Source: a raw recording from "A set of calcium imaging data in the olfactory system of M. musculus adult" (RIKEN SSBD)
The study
The authors use in vivo two-photon GCaMP imaging at several levels of the adult mouse olfactory system, comparing activity during nasal airflow and during odors.

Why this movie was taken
It is one of a series of repeated trials of the same olfactory bulb field (posterior1) at airflow rates including 50, 100, 200 and 300 (probably mL/min). This is rate 50, trial 1. GCaMP (variant not recorded) reports calcium in olfactory sensory neuron axon terminals in glomeruli. Both panels show the same 509 x 509 µm field, 1.99 µm per pixel. Left: fluorescence in gray, fixed contrast. Right: dF/F against the mean of 0-9 s; black no change, red +12%, yellow +32%, white +60% or more, blue -10%, cyan -20%. There are 104 frames, 0.429 s apart, from 0.0 to 44.2 s. Stimulus times are not recorded; airflow onset at about 13 s is only inferred from other sampled trials, and its end is unknown. Frames are 3-frame running means, without motion or bleaching correction; the detector offset is not subtracted. Sniffs cannot be resolved, and fast flicker or banding may be aliasing. The recording was not chosen for its content and may be uneventful.

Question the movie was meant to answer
Does calcium in the axon terminals change during nasal airflow at this rate, and if so when and in which glomeruli?

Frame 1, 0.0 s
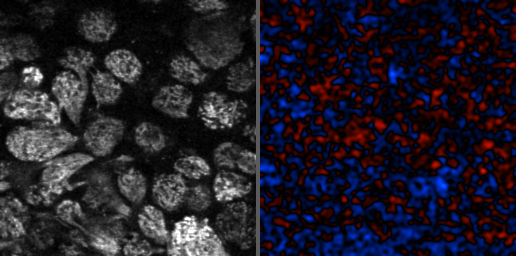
The olfactory sensory neurons end here in the glomeruli of the bulb, where axons from cells expressing the same odorant receptor converge. Spikes arriving from the nose open presynaptic calcium channels, and calcium entry releases glutamate onto mitral, tufted and periglomerular cells; GABA and dopamine from local interneurons can restrain that entry. GCaMP in the terminals therefore reports the input to the bulb, after this presynaptic control.

The terminals fill a few dozen compact, mottled glomeruli, many some 60-100 µm across. The dark gaps probably hold unlabelled juxtaglomerular cells and processes, and the tapered, streaked ends of some glomeruli are probably axon bundles entering. Resting brightness varies widely, but it mixes sensor expression, axon density, focal depth and resting calcium, so it does not rank activity.

The experiment asks whether airflow alone drives these axons. In other work, many mouse sensory neurons respond to mechanical pressure through the same cAMP cascade that odorants use, so flow could recruit particular glomeruli.

For now the terminals appear to be at rest. The dF/F is a fine patchwork of small rises and falls that mostly ignores glomerular borders. One round glomerulus carries a slightly more coherent weak rise, which could be spontaneous or breathing-related input, or just noise.

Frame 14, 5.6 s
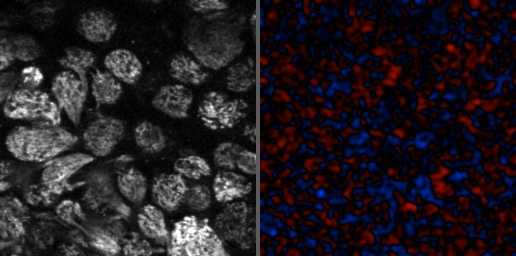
The axon terminals stay near their resting calcium level, and no glomerulus as a whole shows a lasting change. The slightly raised round glomerulus noted at the start lost that rise within a second, so it was a brief fluctuation or noise.

Weak rises and falls instead spread over large parts of the field. The signal dips widely at about 1 s, then is higher in the lower half than the upper half at 2.6 s. These shifts cross glomerular borders and gaps, unlike input carried by one receptor type. Breathing could modulate many axons together, but slight tissue movement or scan-related fluctuation fits as well.

One edge of an oval glomerulus goes from below baseline in the first seconds to slightly above it at 4.7-5.6 s. A few terminals may be drifting upward in calcium, but so small a patch at a border could equally be a slight shift in focus. All this lies within the baseline period, so it shows the variability that an airflow response must exceed.

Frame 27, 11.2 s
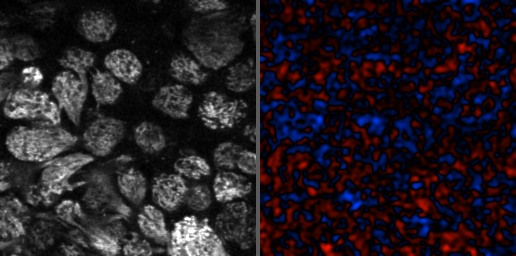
The axon terminals are still near resting calcium, and no glomerulus begins a sustained rise. The oval glomerulus loses most of the raised edge seen at 5.6 s by 6.4 s, so those terminals were not drifting steadily upward as I suggested. They rise weakly again at 8.6 s, but along with neighbouring glomeruli and the gaps between them, and this fades again afterwards.

From 9.4 s, the lower third of the field tends to sit slightly high, while a band across the middle dips at 10.3-11.2 s. Both average below about 1% and cross glomeruli of presumably different receptor identity, so slight tissue movement or scan-related fluctuation is likelier than receptor-specific input; shared breathing drive remains possible.

A small patch stays about 5% below baseline from 9.4 to 11.2 s inside a dim, poorly resolved glomerulus among the lower ones. It could be a brief loss of spontaneous firing in some of its axons, or noise, which weighs more in dim tissue. If airflow starts near 13 s, this is still the quiet state before it.

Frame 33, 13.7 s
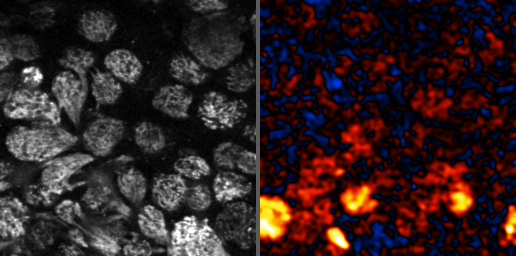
Airflow-related input has probably reached the bulb: calcium climbs in the axon terminals of a selected set of glomeruli. At 12.9 s they are still at baseline. At 13.3 s the glomerulus at the left edge, a small narrow one among the lower glomeruli and one cut by the right edge begin to rise by about 10-20%, and two dim ones, one central and one in a right-hand cluster, start more weakly at the same time. By 13.7 s the first three average roughly 30-45% above rest and the dim pair about 25%. Onset matches the inferred airflow time, though frame averaging blurs it by about one frame.

The rises follow glomerular shapes while anatomy holds still, so movement is an unlikely cause. Several neighbours rise weakly, but the brightest glomerulus and most upper ones barely change. Receptor-specific sensitivity to flow, or to a trace odor, could explain this selectivity; in other work about half of all glomeruli receive airflow-driven input, with amplitudes that differ between them (PMC13116878).

The central riser includes the patch that dipped earlier, so that dip may have been reduced spontaneous input.

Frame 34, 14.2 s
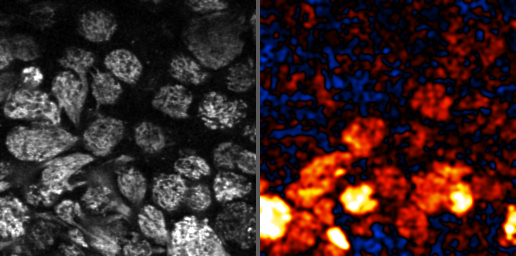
Airflow-related input is still building, and it now recruits a second, weaker tier of glomeruli. Calcium climbs further in the strongest responders: the left-edge glomerulus, the small narrow one and the dim central one now reach about 60% or more in places. The weak, patchy rises of 13.7 s fill in as whole glomeruli, mostly at about 10-20%: the elongated, tapered one, the round one above it, a cluster beside the dim responder on the right, and one higher up. An oval glomerulus beside the brightest one joins them weakly.

Gaps next to the strongest responder stay near baseline, so scattered light from it is unlikely to explain its neighbours' rises. Each glomerulus probably reports its own axons, with receptor-dependent sensitivity setting how many fire and how fast. Continued firing and the sensor's slow kinetics could both keep the signal climbing.

The large oval glomerulus, the brightest one and most upper ones still barely respond, so the input is graded but remains selective. A dim glomerulus cut by the left edge and one beside the upper tapered glomerulus sit a few percent low, a possible first sign of reduced input.

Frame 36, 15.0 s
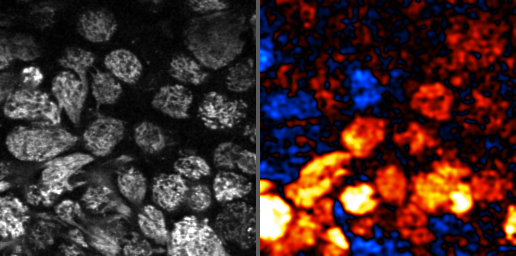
The input is now splitting in two directions: as excitation peaks in the recruited glomeruli, some neighbours drop below rest. The tapered glomerulus reaches about 20% overall and 30% in its hottest part, the cluster on the right strengthens, and slower members such as the small round one near the centre and the large dim one at the upper right fill in weakly. In contrast, the small narrow responder and the one at the right edge are already starting to fade, so their axons may adapt quickly or receive stronger presynaptic inhibition.

Glomerulus-shaped falls appear in a dim glomerulus cut by the left edge (about 12%), in the one beside the upper tapered glomerulus (about 7%) and in the one below the small bright one (about 5%). The large oval one also drifts slightly low. Because the dips match glomerular outlines while anatomy stays still, real loss of terminal calcium is likelier than movement. Interneurons driven by active glomeruli could be restraining calcium entry through GABA-B or D2 receptors; short-axon cells release GABA and dopamine and link many glomeruli, and D2 receptors inhibit sensory terminals (PMC7304284). Those sensory neurons may instead simply be firing less; this movie cannot separate these.

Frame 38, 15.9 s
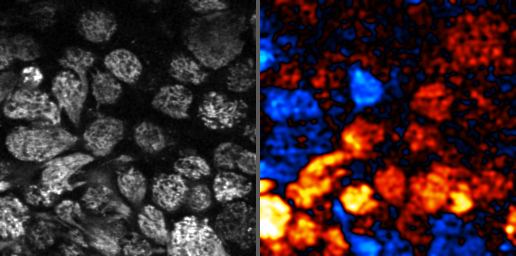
The airflow-related input has passed its peak nearly everywhere, while suppression elsewhere is still deepening. Averaged over each glomerulus, calcium falls from about 50% to 33% in the dim central responder, from about 50% to 20% in the narrow one and from about 42% to 23% in the one at the right edge, while the cluster on the right weakens with its dim partner. The left-edge glomerulus declines more slowly, from about 57% to 50%, and the tapered one loses about a quarter of its rise, so decay differs between glomeruli. Receptor adaptation, presynaptic inhibition or a changing stimulus could each contribute.

The two suppressed glomeruli noted before reach about 8-12% below rest and fill their outlines, and the dim one cut by the left edge reaches about 16%. The large oval one becomes more uniformly low, and the brightest glomerulus, nearly unresponsive until now, dips across its dense terminals. Suppression therefore lags excitation, by roughly one to two seconds. That would suit slow GABA-B or D2 feedback, but sensory axons that stopped firing would look similar as calcium clears and GCaMP decays. The weak rise in the large dim glomerulus at the upper right persists.

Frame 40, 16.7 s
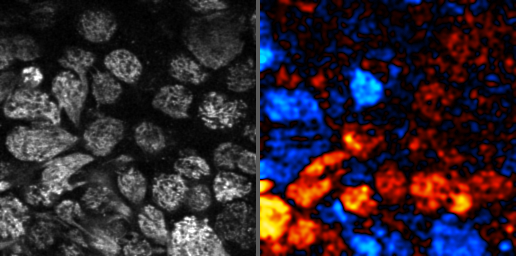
The excitatory input is now receding across the recruited glomeruli, while the suppressed ones stay low. The narrow responder and the one at the right edge, among the strongest at first, are already close to rest at about 5-7%. The left-edge glomerulus, until now slow to decline, falls from about 50% to 32%, the dim central responder to about 19% and the tapered one to 8%. The small round one near the centre is nearly back to rest, but the large dim one at the upper right and the small oval beside the central responder keep about half of their modest rise, so decay speed does not simply follow response size. Flow-driven firing has probably dropped, through receptor adaptation, presynaptic inhibition or a weaker stimulus, with calcium clearance and sensor decay smoothing the fall.

The round glomerulus above the tapered one fades unevenly, keeping a raised strip along one side, which was also its most active part at the peak. That strip may be a subset of its axons, or fibres of another glomerulus running past.

The upper suppressed glomerulus deepens to about 15% below rest, and the brightest one fills in at about 8% below. The oval glomerulus beside the brightest one has crossed from a weak rise to baseline and below. Suppression thus outlasts peak excitation, as slow feedback or reduced sensory firing could both allow.

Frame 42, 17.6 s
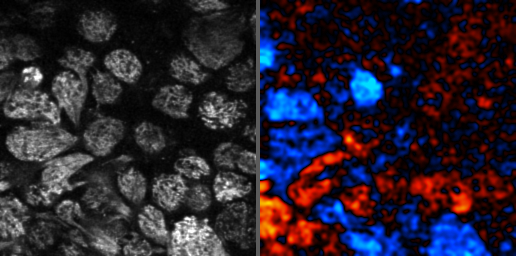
Excitation keeps draining from the recruited axons, while the suppressed glomeruli stay low or sink slightly further. Averaged over each glomerulus, calcium falls step by step from about 32% to 15% above rest in the left-edge one, from about 19% to 8% in the dim central responder, and to roughly 7-11% in the cluster on the right. The small oval member beside the central responder is now patchy and nearly back to rest. So smooth a decline suits weaker firing filtered by slow calcium clearance and sensor decay.

The tapered glomerulus is fading unevenly: its middle returns to about baseline, while one edge and the tissue at its base stay raised. That edge lines up with the strip over the round glomerulus, which favours my earlier idea of fibres running past, although a slight focus shift could also leave such a rim.

The large oval glomerulus becomes more evenly low, and the upper suppressed one holds about 17% below rest. The oval one beside the brightest, which was weakly excited at first, is now about 5% below. Because many other glomeruli remain near baseline, bleaching is unlikely; lasting presynaptic inhibition or reduced sensory firing both still fit.

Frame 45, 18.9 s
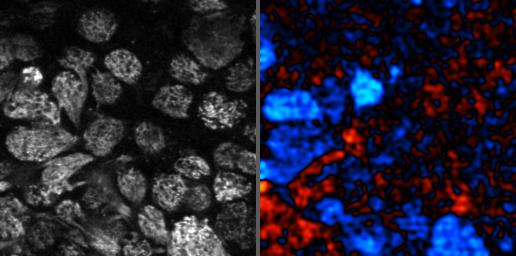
The recruited axons are now close to rest, while the suppressed glomeruli remain low, so the balance has shifted from excitation to suppression. Calcium in the left-edge glomerulus falls from about 15% to 6% above rest. The dim central responder and most of the right-hand cluster break up into patches near baseline, leaving one small raised spot in the cluster. Weaker firing plus calcium clearance and sensor decay still explain this.

The glomerulus below the small bright one holds about 12% below rest. A small round one beside the central responder, raised about 10% at the peak, is now a compact dip of about 10%, and the oval one beside the brightest has reversed in the same way, so some axons go through excitation and then suppression. Because these dips persist as the excited axons empty, any feedback causing them must outlast its drive; a continuing loss of sensory firing fits equally well.

The strip over the round glomerulus stays about 13% above rest, and the tapered glomerulus pairs its raised edge with a slight dip inside. The tissue has moved sideways by only about 0.1-0.2 µm, too little to make such edges, so a slow-decaying group of axons is the better guess there, with a change in focal depth not excluded.

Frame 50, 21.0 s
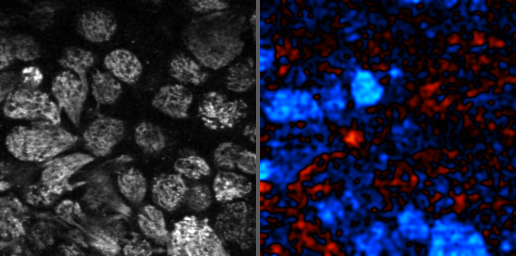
The flow-recruited axons have now returned to rest or just below it, while suppression persists but changes at different rates in different glomeruli. The left-edge glomerulus drops from about 6% above rest to baseline, and the raised spot in the right-hand cluster almost disappears by 21.0 s, as expected when firing has largely stopped and the terminals clear their calcium. The dim central responder goes about 4% below rest, so its axons may now fire less than before the response.

The upper suppressed glomerulus holds about 16% below rest and the brightest one stays about 11% low. The large oval one becomes patchy and closer to baseline, and the dim one at the left edge starts to recover, whereas the oval one beside the brightest, which was excited at first, deepens to a compact fall of about 11%. These opposite trends argue against a single uniform brake or bleaching; locally varying presynaptic inhibition or different reductions in sensory firing would both fit.

The strip over the round glomerulus has shrunk to one compact raised spot that hardly fades. It may hold a small group of still-active axons, though a change in focal depth remains possible.

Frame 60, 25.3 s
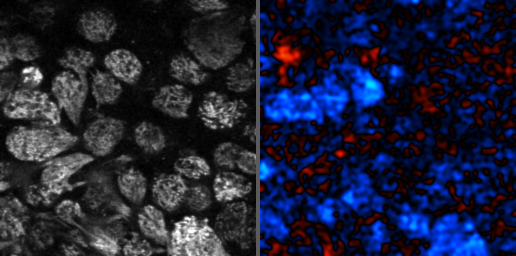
Excitatory input has essentially ended, and the slower suppression is beginning to ease in one glomerulus while it deepens in another. The upper suppressed glomerulus stays near 15% below rest until about 24.5 s, then turns shallower and patchy at 25.3 s, perhaps its first recovery. The upper tapered glomerulus beside it fills in from a partial dip to a coherent fall of about 8%. In trials of this field at rates 100 and 300, sustained excitation drops at about 24 s, so flow probably ends about then if all trials share one timing. Excitation here then faded during flow, as adaptation would allow, while suppression lasted through it. Fading presynaptic inhibition or returning sensory firing could explain the first easing. The brightest glomerulus stays low.

Axons in a dim glomerulus above the small bright one rise weakly from about 22 s, then more clearly to about 13% by 25.3 s. This input does not share the earlier onset; a delayed response, or one to flow ending, is possible, as is spontaneous firing.

The raised spot at the round glomerulus fades from about 13% to 4%, and the tapered glomerulus loses most of its rim. They fade while sideways drift of the tissue grows slightly, so winding-down axon activity fits them better than movement.

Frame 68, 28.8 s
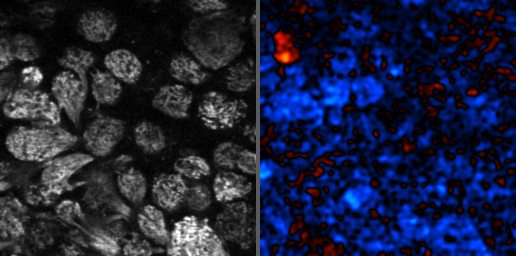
Suppression is now easing in several glomeruli, while one late excitatory input persists. The upper suppressed glomerulus moves from about 13% to 7% below rest, so the recovery suspected at 25.3 s is real. The one below the small bright glomerulus also becomes slightly shallower, and the brightest breaks from a coherent fall into weak patches. The upper tapered one still holds a dip of about 7%, so release is uneven. Fading presynaptic inhibition or returning sensory firing both fit, and the timing suits the probable end of flow. The field as a whole drifts slightly low, so bleaching cannot explain this recovery.

The dim glomerulus above the small bright one now averages about 15% in its lower part and exceeds 20% in places. It lasts several seconds within its outline, and the same glomerulus also rises, usually more weakly, after about 24-27 s in other trials of this field at rates 50 and 100. So this is probably genuine axonal firing tied to the trial, perhaps an offset or rebound response.

The dim central responder, excited at onset, has sunk gradually since about 20 s and its dip of about 9-10% is now compact. An after-suppression of its axons is a fair reading, with slow baseline drift contributing.

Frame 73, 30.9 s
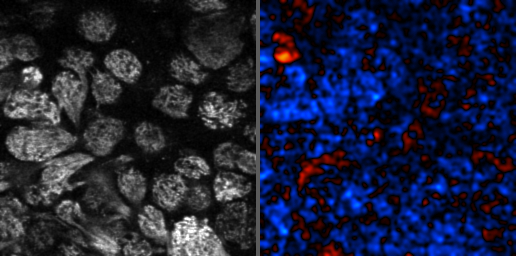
Suppression is letting go of more axons, while the late excitatory input continues on its own. The upper suppressed glomerulus thins to weak patches about 6% below rest, and the upper tapered one, which still held its dip at 28.8 s, follows after 29.6 s. The one below the small bright glomerulus remains low, and the brightest one dips again at 29.2-29.6 s before turning patchy, so recovery is neither simultaneous nor steady. Fading presynaptic inhibition or returning sensory firing would both allow this.

The dim glomerulus above the small bright one stays about 15% above rest in its lower part, just over 20% at its hottest, fluctuating slightly. It outlasts the flow response, so it is not simply a slow version of the same input.

The dip in the dim central responder is less compact but still averages about 6% below rest, and the left-edge glomerulus is also about 5% low. Since both were strongly excited at onset, a slow after-suppression remains plausible, although a mild fall of the whole field accounts for part of it. The elongated tapered glomerulus regains a raised rim, and another upper-right glomerulus gains a faint one; a small change in focus or weak activity in a few axons could cause such border-limited changes.

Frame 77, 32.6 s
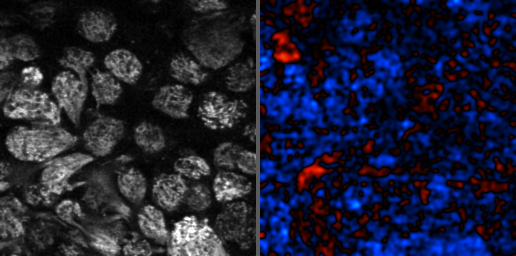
The late excitatory input is starting to weaken, while the suppressed axons continue a slow, uneven return toward rest. In the dim glomerulus above the small bright one, the hottest part falls from roughly 23% to 15% above rest, mostly after 30.9 s. Its axons are probably firing less as calcium clears, though this is still within the range of its earlier fluctuations. A second dim glomerulus near the top edge is faintly raised, perhaps weak spontaneous or late input.

The glomerulus below the small bright one changes from a fairly even fall of about 7% to a more broken one of about 5%. This fits fading presynaptic inhibition or returning sensory firing, but the change is small.

The rim on the elongated tapered glomerulus persists and concentrates at one end, reaching about 12%. It hugs a border while the interior stays near baseline, as a shift would make it, but the tissue has moved sideways by only about 0.3 µm, enough for just 1-2% there. Weak activity in the axons along that border, or a small change in focal depth, is therefore likelier.

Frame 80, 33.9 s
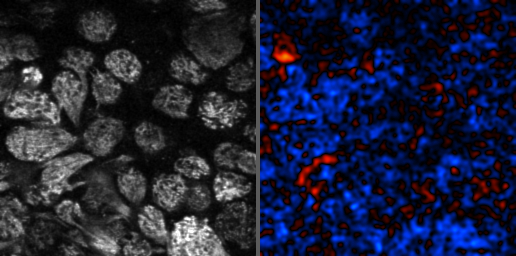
The late input to the dim glomerulus above the small bright one is not simply running down. Its upper part fades, but its lower edge strengthens from about 10% to 14% on average, reaching about 20% at its hottest by 33.9 s. The decline I suggested at 32.6 s was therefore probably a fluctuation. Some of its axons may still be firing, with activity or presynaptic control varying within the glomerulus, although so local a gain could include a small focus shift.

The faint rise in the other dim glomerulus near the top edge is gone by 33.5 s, so any input there was weak and brief.

Along the elongated tapered glomerulus, the raised end stretches into a thin arc following its border while the interior stays near or below baseline. A border arc suggests a shift of the tissue, but sideways movement remains too small to produce it, so a change in focal depth or weak firing in that part of the axon bundle both stay open.

The formerly suppressed axons show no clear further recovery: the glomerulus below the small bright one and the brightest one remain slightly and patchily low.

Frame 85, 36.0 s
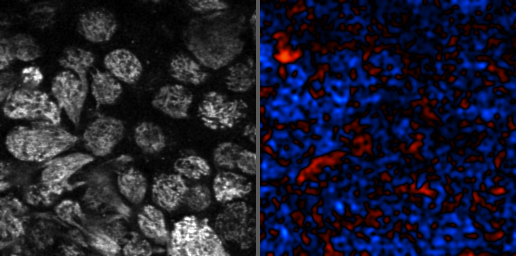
Late calcium activity persists at a low level, and part of the flow-recruited group may be receiving weak input again. In the elongated tapered glomerulus, the thin border arc broadens into the upper body and toward the tapered end, at only about 8-12%. From about 35.2 s the round glomerulus above it gains a faint, incomplete rise, returning from slightly below to about its resting level on average. Since both responded at flow onset, sparse renewed firing is more plausible than at 33.9 s, though a slow focus shift could still affect these neighbours together.

The dim glomerulus above the small bright one stays raised, its lower edge easing only slightly to about 13%, or 17% at its hottest, so its input probably continues.

The brightest glomerulus moves from a broad low toward baseline after 34.8 s, but the surrounding gaps lift too, so this is not clear evidence of fading presynaptic inhibition. The one below the small bright glomerulus remains patchily low.

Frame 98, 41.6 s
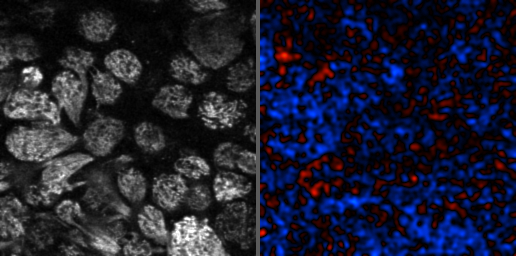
The axons are now largely back near rest, and the possible second round of input to the flow-recruited group has not held up. The faint rise in the round glomerulus is gone by about 37.8 s. In the elongated tapered glomerulus the filled rise thins to an arc by 36.9 s and then to fragments. From 39.9 s it returns as a weak rim around an interior near or below baseline. Any renewed firing was therefore brief and weak; the tissue's sideways position hardly changes over these seconds, so the remaining rim reflects either a few active axons or a slight change in focal depth. The upper tapered glomerulus gains a similar raised border.

The dim glomerulus above the small bright one stays raised, but its hot lower part shrinks and eases to about 7%, or 12% at its hottest, so its input is probably waning slowly.

The glomerulus below the small bright one remains patchily low, and the brightest turns low again. Residual presynaptic inhibition or reduced firing could contribute, but nearby gaps are low too, so slow baseline drift or bleaching may now account for much of this.

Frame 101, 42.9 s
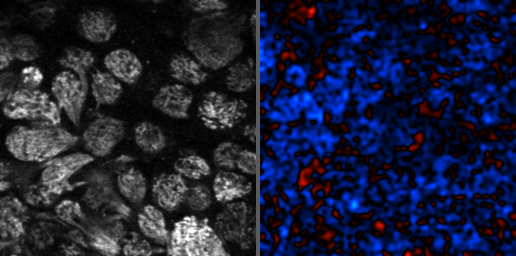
The axons remain close to rest, with only weak activity left in two dim glomeruli. The one above the small bright glomerulus loses most of its remaining raised patch by 42.9 s, when its lower part averages only about 3% above rest, so its long input is probably ending as firing drops and calcium clears. Meanwhile the other dim glomerulus, near the top edge, rises again from about 42.1 s, by about 4% on average. It was briefly raised around 32 s too, so sparse spontaneous or breathing-related firing is plausible, although dim tissue makes small changes look large in dF/F.

The glomerulus below the small bright one stays low, but neighbouring glomeruli and gaps are also weakly low. Slow drift or bleaching therefore explains this at least as well as residual presynaptic inhibition. The elongated tapered glomerulus keeps only part of its raised rim, and the small bright one shows a faint ring-shaped dip; a slight focus shift could make such border patterns, and they are too weak to read as input.

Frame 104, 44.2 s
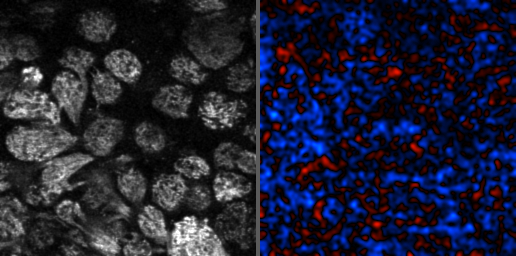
The axons end the recording near rest, with only weak fluctuations left. The dim glomerulus above the small bright one regains a small raised patch, under 10% even at its hottest, by 43.8-44.2 s, so sparse firing may still flicker there, though this is close to its noise. The other dim glomerulus, near the top edge, shrinks to a thin strip as its brief rise fades.

The glomerulus below the small bright one becomes less evenly low, but nearby gaps lift too. This partial lift favours slow baseline fluctuation over bleaching alone, and says little about presynaptic inhibition. The elongated tapered glomerulus keeps a weak raised rim along its upper border toward the tapered end.

In this trial, then, calcium rose in selected glomeruli from about 13.3 s and was nearly back to rest by 19-21 s, while suppression elsewhere lasted until about 24.5 s and then eased. Repeat trials of this field show nearly the same excitation at the same time, so the response is locked to the trial's stimulus. Without recorded flow times, airflow as that stimulus remains inferred.

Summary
Olfactory sensory axons converge by receptor type in glomeruli, where spike-driven calcium entry releases glutamate onto bulb neurons and interneurons can restrain that entry. GCaMP in the terminals reports this input. Until 12.9 s the terminals stayed near rest, with only weak fluctuations that mostly crossed glomerular borders. From 13.3 s calcium rose in selected glomeruli: at the left edge, in a small narrow glomerulus and at the right edge, and more weakly in dim central and right-hand ones. A weaker tier followed by 13.7-15.0 s. The strongest reached about 60% or more in places and most peaked at 14.2-15.0 s. The narrow and right-edge ones were nearly back to rest by 16.7 s, the left-edge one only by 19-21 s. Other glomeruli fell about 10-18% below rest, starting at about 14.5-16 s, and most held until about 24.5 s before easing unevenly. A few, such as the oval one beside the brightest, were first excited and then suppressed. From about 22 s one dim glomerulus rose separately. Weak late rims elsewhere may be a few active axons or a small change in focal depth; sideways movement was too small to explain them.

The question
Largely answered. Terminal calcium clearly changed, beginning at 13.3 s and peaking at about 14-15 s, in a graded subset of mainly lower glomeruli: the left-edge, narrow, right-edge, dim central, tapered and right-hand ones, plus the round one above the tapered one. The 13.3-15.0 s frames show the rise; 15.0-21.0 s show its decay and the suppression of other glomeruli, including the brightest. Changes filled glomerular outlines while anatomy held still, so movement is unlikely. Three repeat trials at this rate show almost the same pattern at the same time, so it is locked to the trial. In single trials at rates 100 and 300 the excitation starts at the same time but lasts until about 24 s, so flow probably ran from about 13 to 24 s and the excitation at rate 50 mostly decayed during it. Flow times are not recorded, and there is no trial without flow, so airflow cannot be separated from a trace odor or changed breathing.

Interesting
1. Suppression began about one to two seconds after excitation, lasted after excitation had decayed, and started to lift near the probable end of flow. It could be GABA-B or D2 feedback, or a loss of tonic sensory firing. Its similar depth at rates 50 and 300, where excitation is transient or sustained, leans toward reduced sensory firing or a tonic brake rather than feedback proportional to excitation. I am fairly sure of the dips, unsure of the cause. Test by blocking these receptors and by imaging sensory neurons in the nose; reduced firing there would favour a peripheral cause.

2. Excited glomeruli decayed at different rates: the narrow one lost nearly all its rise within about two seconds of its peak, the left-edge one took about twice as long. At rate 300 both stayed high until about 24 s, so the fast decay depends on flow rate. Receptors may adapt differently, or presynaptic control may vary. I am confident of the difference, though display saturation hides the true peaks. Longer flow steps and receptor-tagged glomeruli would test it.

3. The dim glomerulus above the small bright one, outside the early response, stayed raised from about 22 s, averaged about 15% and exceeded 20% at its hottest, and weakened late. It also rose, later and usually more weakly, in the other rate-50 trials and in one rate-100 trial, but not in one rate-300 trial. A delayed or offset response, or rebound, is therefore likelier than chance firing; I am fairly sure it is neural, because the tissue hardly moved. Steps of different length and respiration recording would test whether it follows flow offset.

